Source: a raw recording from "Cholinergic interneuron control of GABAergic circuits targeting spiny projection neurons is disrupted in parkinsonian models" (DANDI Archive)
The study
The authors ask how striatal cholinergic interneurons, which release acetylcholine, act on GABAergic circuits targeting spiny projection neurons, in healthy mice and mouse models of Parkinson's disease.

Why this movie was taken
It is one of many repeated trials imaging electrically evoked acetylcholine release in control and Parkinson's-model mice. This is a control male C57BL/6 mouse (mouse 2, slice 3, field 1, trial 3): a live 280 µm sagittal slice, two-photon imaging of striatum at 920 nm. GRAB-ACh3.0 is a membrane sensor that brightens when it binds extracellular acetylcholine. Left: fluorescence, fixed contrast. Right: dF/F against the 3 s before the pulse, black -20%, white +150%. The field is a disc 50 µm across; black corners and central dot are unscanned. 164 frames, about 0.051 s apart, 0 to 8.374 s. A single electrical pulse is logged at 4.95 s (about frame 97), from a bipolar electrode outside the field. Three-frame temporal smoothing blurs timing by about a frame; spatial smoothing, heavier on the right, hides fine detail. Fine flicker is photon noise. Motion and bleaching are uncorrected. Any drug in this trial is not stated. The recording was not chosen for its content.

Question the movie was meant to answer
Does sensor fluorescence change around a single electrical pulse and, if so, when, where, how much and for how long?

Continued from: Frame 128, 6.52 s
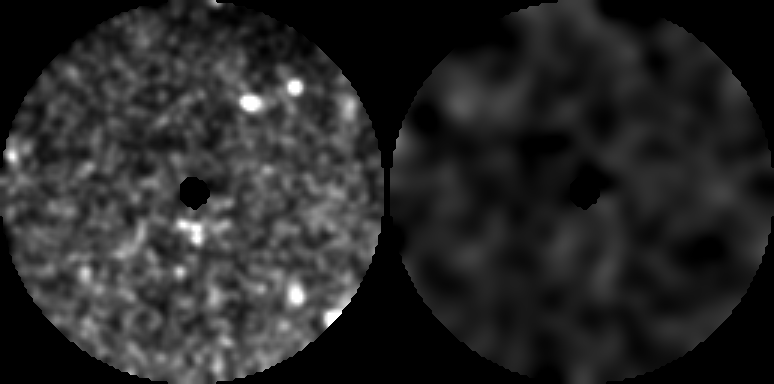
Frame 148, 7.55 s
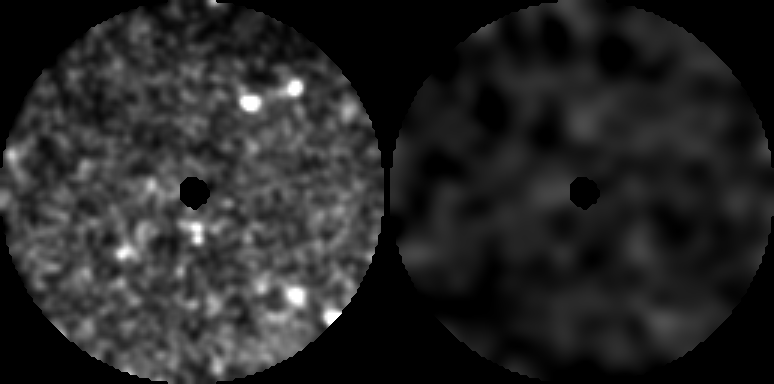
The striatal neuropil remains at rest 1.6 to 2.6 s after the pulse, with no rebound release and no sustained fall in GRAB-ACh3.0 signal. In other work, acetylcholine acts back on muscarinic M2 and M4 autoreceptors to curb its own release (PMC4204445). A single pulse cannot test that here, because ready and restrained terminals look alike when no synchronous spike arrives. Overall dF/F stays near baseline, which argues against large bleaching in this second or lasting extra acetylcholine.

The upper-left patch left open in the last note has broken up by 6.68 s, so it was probably noise. A dark patch nearby recurs at 7.40 and 7.55 s, which share no photons, but the same area was light at 7.19 s. That swing, and its small extent, fit noise better than a cholinergic pause.

Sensor-bearing membrane nearly encircles the gap below the centre at 6.68 s, and the oblique line lies along that rim at 6.88 and 7.04 s, so the line is more likely part of the border than a separate process.

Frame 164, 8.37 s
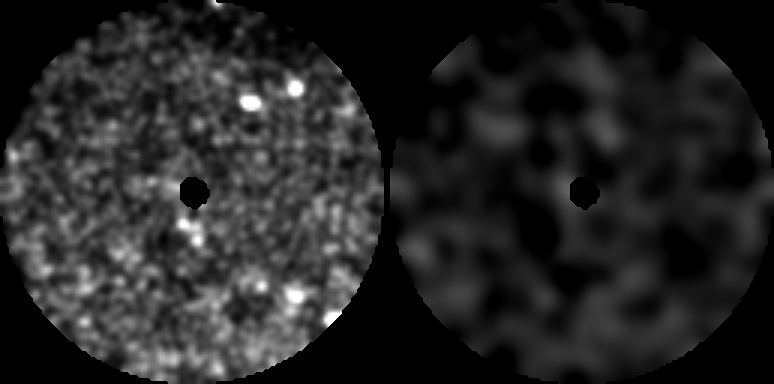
The striatal neuropil ends the recording at rest, with no second synchronous acetylcholine release in the 3.4 s after the pulse. GRAB-ACh3.0 dF/F stays within a percentage point or two of its level just before the pulse, and its patches rearrange between frames sharing no photons. The stronger light and dark mottling at 8.37 s probably reflects fewer frames to average at the end of the recording, rather than local release beside pauses.

Across the trial, the neuropil shows one broad rise at the pulse, about 19 percentage points above its pre-pulse level, that falls with a time constant near 0.2 s and is mostly gone within 0.3 to 0.5 s. That fits one volley from many cholinergic axons, cleared by acetylcholinesterase and diffusion and then limited by sensor unbinding. One trial gives the size of the field-wide response here, but not its release sites, its variability or any weak later pause; repeats would be needed.

The oblique bright line again borders the gap from 7.71 to 8.22 s, supporting a membrane-bounded structure, though it reaches slightly past the gap, so an adjoining process remains possible.

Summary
Striatal cholinergic interneurons release acetylcholine from dense varicose axons. GRAB-ACh3.0 brightens as that transmitter reaches the neuropil membrane, while acetylcholinesterase and diffusion clear it. Before the pulse (0 to 4.88 s), no synchronous release stood out, and brief dF/F patches rearranged as photon noise would. Field-averaged dF/F nevertheless fell from about 10% above the pre-pulse reference to slightly below it, mostly in the first two seconds, with no event attached.

At the pulse, dF/F rose across almost the whole neuropil, from about -1% at 4.88 s to 16% at 4.98 s and a peak of 17% at 5.03 s, as expected if one shock recruited many overlapping cholinergic axons. It then decayed with a time constant near 0.2 s, to 10% at 5.14 s, 3% at 5.29 s and about zero by 5.45 s. Clearance and sensor unbinding probably both shaped this decay. The rise was uneven: a strip near the lower-right edge rose more than twice as much as the field, while the bright cluster below the centre hardly responded. No second synchronous release, rebound or sustained pause was visible through 8.37 s. The tissue stayed in place, which rules out drift as the cause.

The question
Yes. Sensor fluorescence rises with the pulse, by about 19 percentage points above the level just before it, against field-wide noise of about 1. It begins in the frame containing the pulse (4.93 s), peaks at 5.03 s, falls to half about 0.2 s after the pulse and is down to a tenth by 0.5 s. Smoothing limits onset timing to about a frame. About nine tenths of the field rises. The inner neuropil leads the rim by about a frame, but three other control recordings show the same order, so scanning order is the likely reason and no wave can be claimed. A second field in this mouse responded almost identically (about 20%), whereas one field in each of two other control mice rose by about 70 to 77%; this mouse's fields are about half as bright, so weaker sensor expression over non-responding background could explain part of the difference, as could less release. Cholinergic origin is inferred from the sensor, because no blocker was shown.

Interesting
First, dF/F starts high and sinks by about 12 percentage points before the pulse, with a time constant near 2 s. The compact bright spots sink at least as much, although they respond to the pulse on average less than half as strongly as the neuropil, and the three other control recordings also start high. That favours bleaching over falling tonic acetylcholine. Moderate confidence. Compare trials with and without a muscarinic antagonist that blocks the sensor, or with tetrodotoxin.

Second, the response is patchy. The lower-right strip, roughly 10 by 6 µm, rises by about 45 to 50% and remains visible until about 5.39 s; it lasts longest largely because it starts highest. The response pattern recurs between frames sharing no photons, so it is real in this trial. Denser varicosities, weaker local acetylcholinesterase, more responsive sensor membrane or less background could explain it. High confidence in the patch, low in its cause. Check whether it recurs across trials, then stain for the vesicular acetylcholine transporter and acetylcholinesterase.

Third, a sensor-poor gap about 4 µm wide below the centre persists throughout, partly rimmed by bright membrane that includes an oblique line, a cluster with a short arm and a dot; a faint bridge between the two upper bright spots also persists. The gap could be a capillary, thick dendrite or soma edge. High confidence that it is real anatomy, low in its identity. A z-stack with a vessel dye or neuronal fill would distinguish these.

